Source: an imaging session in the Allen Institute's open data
# A column of visual cortex whose sustained response fades when the mouse stands still

When a picture flashed in front of this mouse, some 42% of the neurons recorded in her primary visual cortex built up their activity for as long as it lasted. When she stood still, their average response all but vanished. A smaller group, which fired when the picture disappeared, lost nothing. Which moment of a picture the cortex emphasised therefore depended on the animal's state.

Depth mattered too. Cells that marked the picture's disappearance were several times as common at 190 µm as at 229 µm. Ten of the deepest neurons identified a picture at least as well as thirty from any of the upper six planes. And for about a second after the mouse earned water, the column fell into a lull.

## The circuit and the experiment

Primary visual cortex receives the eye's signals through the thalamus. That input arrives mainly in layer 4, passes up to layers 2 and 3, and leaves for distant targets partly through layer 5. Local inhibitory cells, and inputs that report arousal and movement, adjust each step.

This Allen Institute session followed 3,205 neurons in one six-month-old female mouse, head-fixed on a running disc. They lay in eight planes, 41 to 307 µm deep, beneath a square of cortex 400 µm wide. Excitatory and inhibitory neurons alike carried a fast calcium indicator, jGCaMP8s, tethered to ribosomes to keep it in the cell body. The two kinds cannot be told apart here. Activity is given as ΔF/F, the percentage by which fluorescence exceeds its baseline. Images came 11 times a second, so finer timings are averages.

The mouse was still in training, at the stage that introduces natural pictures. One of eight pictures flashed for 250 ms, followed by 500 ms of grey, over and over for an hour. Licking 150–750 ms after a change of picture earned water. Five minutes of grey screen came before and after the task, and ten showings of a short film ended the session.

She caught 93 of 259 changes (36%) and licked at 3 of 38 sham changes (8%), but cut short half of all trials by licking early. Her success peaked at 66% in the second quarter of the hour and fell to 10% in the last. She ran through 87% of the flashes, slowing by about 6 cm/s in time with each one.

All measurements below come from this one session. Other work is marked as such, and the mechanisms are interpretations.

## 1. Neurons divide each flash into four moments

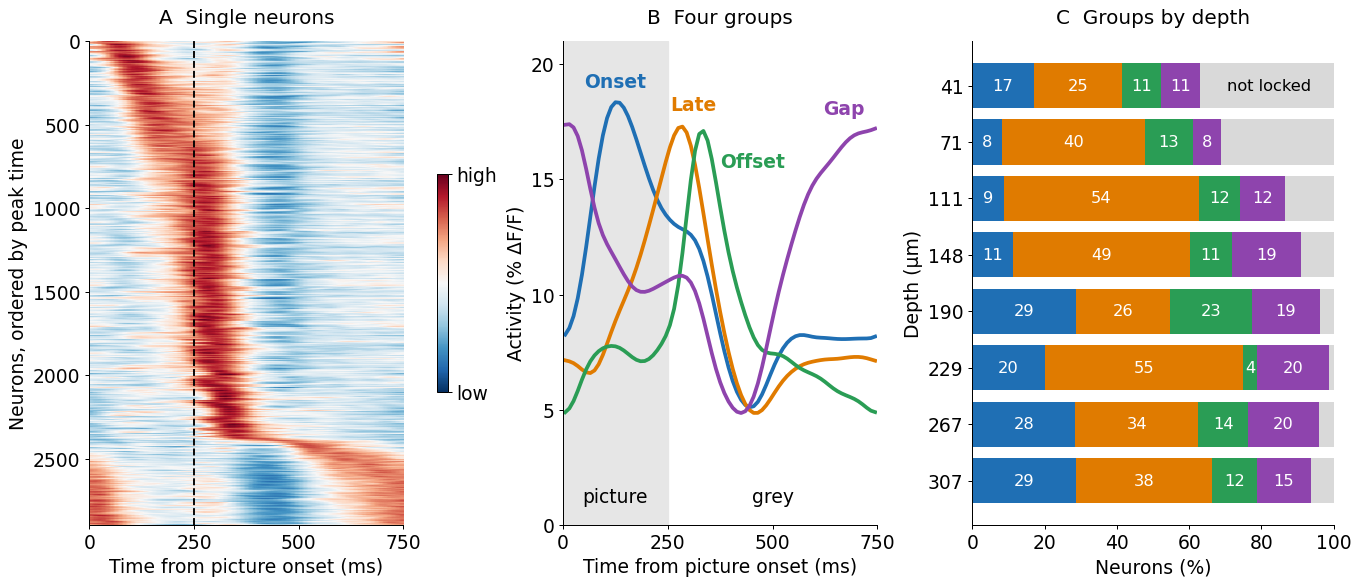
Nine in ten neurons followed the flash cycle with a repeatable time course. Their peaks form a continuum (A), which is usefully cut into four groups (B).

Onset cells, 19% of all neurons, peaked about 125 ms after the picture appeared. Late cells, 42%, climbed through the picture and peaked at about 285 ms. Offset cells, 13%, responded weakly to the picture and then jumped when it vanished, peaking at about 325 ms. Gap cells, 16%, were most active during the grey. Four in five of these neurons kept their group from one half of the flashes to the other, and about two in three from one set of pictures to another. The late group's size ranges from 39% to 53% depending on how much of the surrounding tissue's glow is discounted.

Calcium accumulates, so these peaks can trail the firing. The late cells' estimated firing peaked at about 200 ms, during the picture. Sorted by estimated firing, onset cells outnumbered late cells, 34% to 27%.

The mixture changed abruptly with depth (C). Between 71 and 148 µm, only 8–11% of neurons were onset cells. At 190 µm, 29% were onset cells, as in the deepest planes, and 23% were offset cells. They were fast, reaching half their peak about 50 ms after the screen changed. At 229 µm, offset cells fell to 4% and late cells rose to 55%. This contrast held in every quarter of the hour, with or without correction for the surrounding glow.

Brisk responses to both appearance and disappearance are what direct thalamic input should produce. A reasonable guess is that the 190 µm plane cuts through a thin band of such input, and that the late cells depend more on excitation that builds up within the cortex. That depth is unusually shallow for layer 4, however, and no anatomy confirms it.

## 2. The late response fades in a still mouse, and the offset response does not

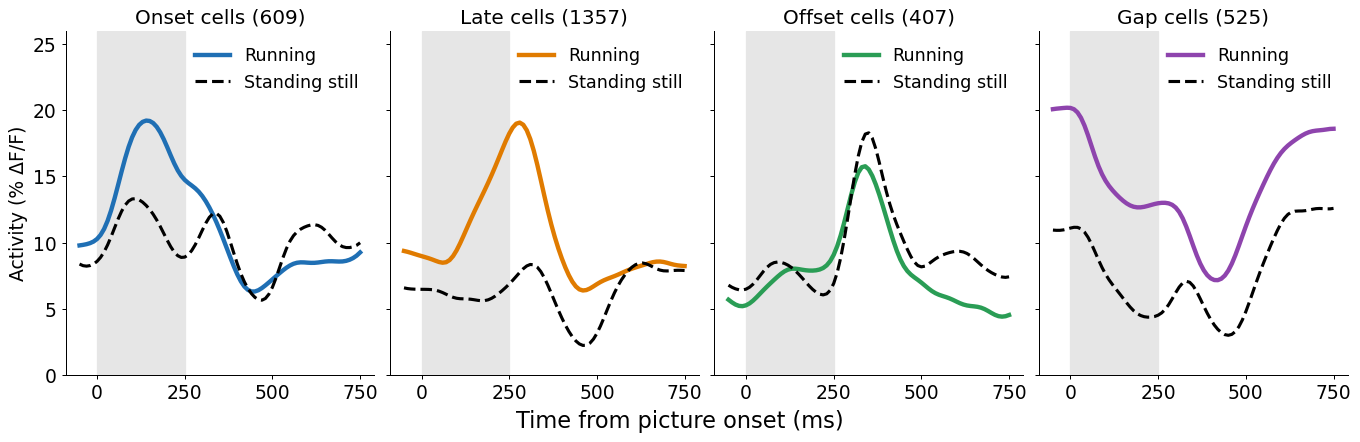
The mouse stood completely still for 122 repeated flashes, spread over 26 pauses, mostly in the last quarter of the hour. The figure compares these with running flashes of the same pictures, typically half a minute away. Shading marks the picture.

Late cells rose by 9.0% ΔF/F during running and by 0.2% during stillness. Their response was smaller in 25 of the 26 pauses, and the loss appeared at every depth. Onset cells kept about 60% of their first response but lost most of its continuation. Offset cells reached 116% of their running response, not reliably different from no change. Gap cells worked from a lower level but kept 90% of their rise.

Late cells with a strong favourite picture kept about a third of their response to it. Even so, the code suffered. A hundred randomly chosen neurons identified the picture on 95% of the running flashes and 67% of the still ones, using a read-out learned mostly during running.

The effect grew steeply at low speeds and then levelled off. Across all repeated flashes, the late response was about 1% ΔF/F below 1 cm/s, 4% at 1–5 cm/s, 6% at 5–10 cm/s, 9% at 10–20 cm/s and 10% above 30 cm/s. The mouse's habit of braking at each flash did not cause it, because it was larger when she held her speed. Even during running, it declined from 12.1% to 7.5% over the hour while the offset response held steady.

Electrical recordings have shown that locomotion shifts neurons in this area from transient to sustained responses, possibly because the thalamus switches from bursts to steady firing (Horrocks and colleagues, 2024, Nature Communications). This session agrees, and shows how unevenly the effect falls. One possible mechanism is that a resting circuit shuts itself down soon after the first volley, whereas an aroused one lets excitation keep growing. Cells that need time to build up would then lose nearly everything. Pupil size was not available, so running and arousal cannot be separated.

## 3. Gap cells prefer grey, but carry a trace of the picture

The 525 gap cells dipped to 5.6% ΔF/F about 200 ms after each picture ended, then climbed to 16.9% before the next. Such a climb looks like anticipation, but two observations favour a plainer account.

First, these cells were already active on the grey screen before the task began. While the mouse ran there, they averaged 15.2% ΔF/F, against 7.0% for the other three groups. When she stood still, both averaged about 8%. Second, their activity did not grow as the wait for a change lengthened. It was 16.9% after three to five repeats and 16.8% after twelve to fifteen. They seem to be cells that running excites on a blank screen and that pictures interrupt.

Their recovery was nonetheless specific. In 73% of them, the size of the climb depended on which picture had just been shown. It averaged about 19% ΔF/F after a cell's best picture and 3% after its worst, measured on separate flashes. Their estimated firing in the gap also differed about threefold between pictures, so fading calcium is not the explanation. A hundred random neurons identified the preceding picture from the late gap about 70% of the time, or 37% with lingering calcium discounted, against 12.5% by chance.

In well-trained mice doing this task, 60% of the inhibitory neurons that express the peptide VIP were suppressed by familiar pictures and ramped up between them. Only 1.4% of excitatory cells were classed that way (Garrett and colleagues, 2020, eLife). The definitions differ, but VIP cells are too rare to make up a sixth of all neurons, so many gap cells here are probably excitatory. Rebound from picture-specific inhibition, or an afterimage arriving from the retina, could explain their selectivity. Nothing here shows that the mouse used it as a memory.

## 4. The deepest neurons are by far the most dependable

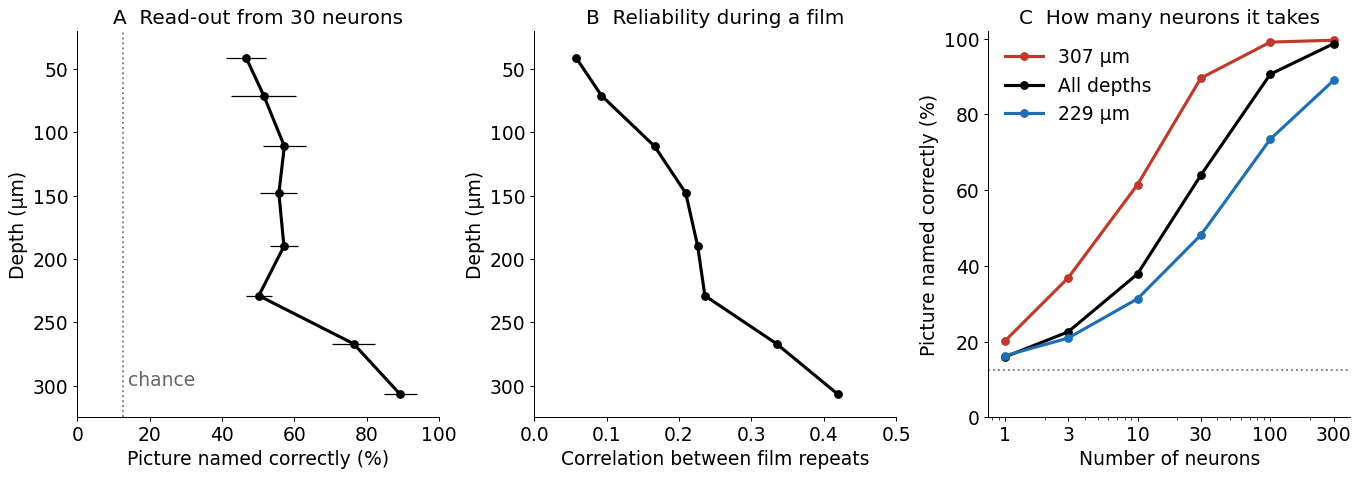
Thirty neurons from any of the upper six planes identified the picture on 47–57% of single test flashes. Thirty from 267 µm scored 76%, and thirty from 307 µm scored 89% (A; bars show the spread between random sets of cells). It took 300 neurons at 229 µm to match those thirty. A mixed sample from all depths needed 100 neurons to reach 91% and 300 to reach 99% (C).

The picture explained more than 30% of the flash-to-flash variance in 118 of the 356 deepest neurons. It did so in none of the 540 neurons at 229 µm, and in 4–7% of those in each plane above. A typical cell's response to its favourite picture was no larger at 307 µm than at 229 µm, but about 30% less variable. The best-tuned fifth of the deep cells also responded twice as strongly as the best fifth at 229 µm.

A few exceptional cells did not account for this, since the deepest plane still scored 85% without its best tenth. Its measurement noise was ordinary, and its surrounding glow was less informative than its cells. Its calcium signals faded more slowly, which may help, but estimated firing kept the lead, at 70% against 36–47% for the upper six planes. The film gave an independent check (B): a typical neuron's response correlated between showings at 0.09 at 71 µm, 0.24 at 229 µm and 0.42 at 307 µm.

Responsiveness is known to increase from layer 2 down to layer 4 (O'Herron and colleagues, 2020, eNeuro). The surprise here is the step in the picture read-out. It coincided with a change in the tissue, as cell bodies became sparser and widened from about 10.6 to 12.5 µm. These may be layer 5 neurons lying unusually near the surface, which would fit an input band at 190 µm. By depth alone they would be near the top of layer 4. In either case, a large cell that pools many inputs could average away the fluctuations of each.

## 5. Repetition weakens the early response at every depth

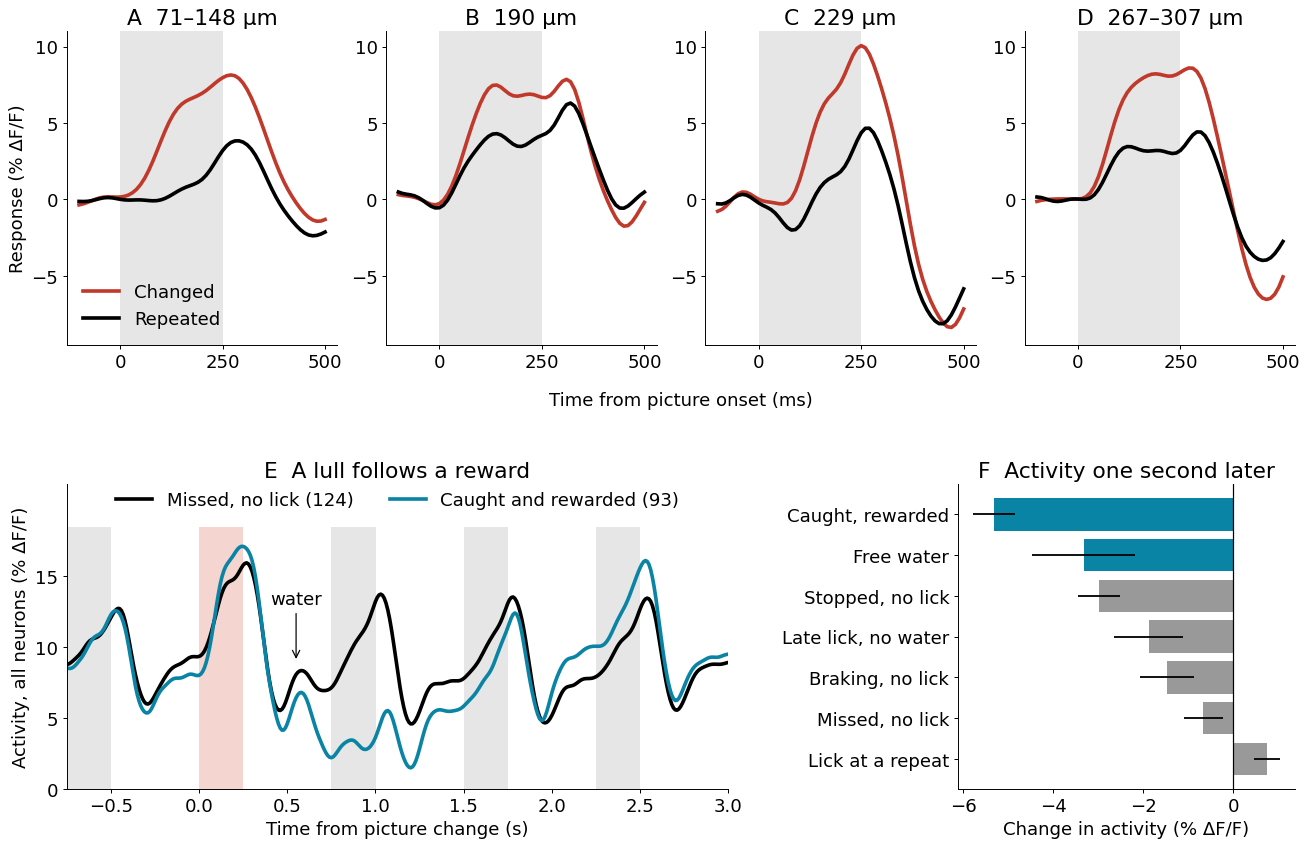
The top row compares a changed picture with the last repeat before a change. Between 71 and 148 µm, a repeat produced almost no net response from 50 to 200 ms, only 0.4% ΔF/F. A change produced 4.5% (A). The 229 µm plane behaved similarly, at −0.3% against 3.4% (C). Repeats kept about half the response at 190 µm, 3.6% against 6.1% (B), and in the deepest planes, 2.8% against 6.1% (D). The upper population reached half its peak at 110 ms after a change and 220 ms after a repeat.

That delay belongs to the population average. Strongly tuned upper cells answered their favourite picture in 80–85 ms whether it was changed or repeated, though repeats drew only about 40% of the rise. What remained was largely cancelled by the fall of other cells, gap cells among them. A change broke that balance, giving 3.6% even when the mouse never licked.

Across the column, 21% of neurons responded more to a picture's first flash than to its last, and 0.6% did the reverse. Without a lick, mean activity had adapted by the second flash. Offset cells peaked equally high after changes and repeats, so their signal was indifferent to both repetition and running.

The probable mechanism is adaptation of the inputs that the last picture used. Model networks with depressing synapses solve this task and resemble the mice in their activity and errors (Hu and colleagues, 2021, PLoS Computational Biology). Strongly tuned cells at 190 µm kept 75% of their rise on repeats. If that plane is the input band, the upper cells' greater loss may be added inside the cortex.

## 6. The column registered most of the changes the mouse missed

A read-out of the full population flagged 95% of the caught changes and 83% of the missed ones, at a threshold that wrongly flagged 5% of repeats. Some misses were merely slow, as 36 of the 166 drew a lick just after the deadline. But the neurons also flagged 78% of the changes that drew no lick at all. On those trials the mouse did not even slow more than usual.

Detecting a change took more cells than naming a picture. On a scale where 0.5 is chance and 1 is perfect, 100 neurons separated changes from repeats at 0.77, 300 at 0.88 and the whole population at 0.97.

The same signal separated caught from missed changes only weakly, at 0.67. This fell to 0.58 once picture, time in the session and running speed were allowed for. The mouse had strong biases, catching 12% of changes to her worst pictures and 64% to her best, whereas the neurons flagged 76–97% for every picture. At this stage of learning, the main limit probably lay in motivation or in turning the signal into a timely lick.

## 7. A reward is followed by a second-long lull

After a caught change, mean activity over the next flash cycle fell from 8.9% to 3.7% ΔF/F, and the following picture evoked little (panel E above). Estimated firing fell by about a third. Activity dropped reliably in 32% of neurons and rose in 2%. At 229 µm, 52% of neurons dropped.

The mouse braked almost to a halt before licking, then drank at about 6 cm/s, so some loss is expected from slowing. Yet that explained only part of it (F; bars show standard errors). The drop was 5.3 percentage points after a rewarded catch. Without licking, it was 1.5 after similar braking and 3.0 when she was nearly stopped during the measured cycle. It was 1.9 when she braked for a change but licked too late for water. Brief, unrewarded licking at a repeat produced no drop, and eleven free rewards produced 3.3 points. About 2.9 points remained after allowing for speed, licking and the change itself. They could belong to the reward or to the act of drinking it.

Activity had largely recovered one cycle later, as she picked up speed but still licked just as fast, about six times a second. That argues against jaw movements shaking cells out of focus. A blink or squint as the water arrived cannot be excluded.

During the lull, the deepest neurons rose and fell about four times a second, with nearly the same timing as when the mouse stood still. The 250 ms flashes could themselves set that rhythm. One guess is that reward briefly tips the thalamus and cortex into their resting mode, once the next picture no longer matters.

## 8. Strongly tuned cells with the same favourite picture fluctuate together

Two neurons' trial-to-trial fluctuations correlated at 0.038 on average. Running and slow drift explained little of this, leaving 0.034, though leftover glow probably contributes. Distance mattered modestly. Within a plane, the correlation fell from 0.054 for neighbours 15–30 µm apart to 0.040 beyond 300 µm. Neighbours were barely more alike in picture preference than distant cells.

Across all neurons, preference mattered no more than distance: cells in different planes correlated at 0.046 if they shared a favourite picture and 0.037 if not. It counted for more among the 583 most strongly tuned neurons, half of which lay in the two deepest planes. With running and drift allowed for, those sharing a favourite correlated across planes at about 0.07, roughly twice the 0.03 of other pairs. The bond was strongest while that picture was being flashed. A weaker one was present on the grey screen before the task, 0.040 against 0.029. It was no stronger afterwards, at 0.028 against 0.020, so this hour of training left no sign of tightening it.

The shared activity had many parts. One column-wide signal predicted only 3–5% of a neuron's fluctuations, whereas 150 patterns of activity in other planes predicted 13–27%, depending on depth. Common input or preferential wiring among similarly tuned cells is the likely source. Small eye movements could add to it during the pictures, but explain the bond on a blank screen less easily. The column appears to hold loosely coupled, interleaved groups that span its depth, whose drive from each picture varies with running, repetition and reward.

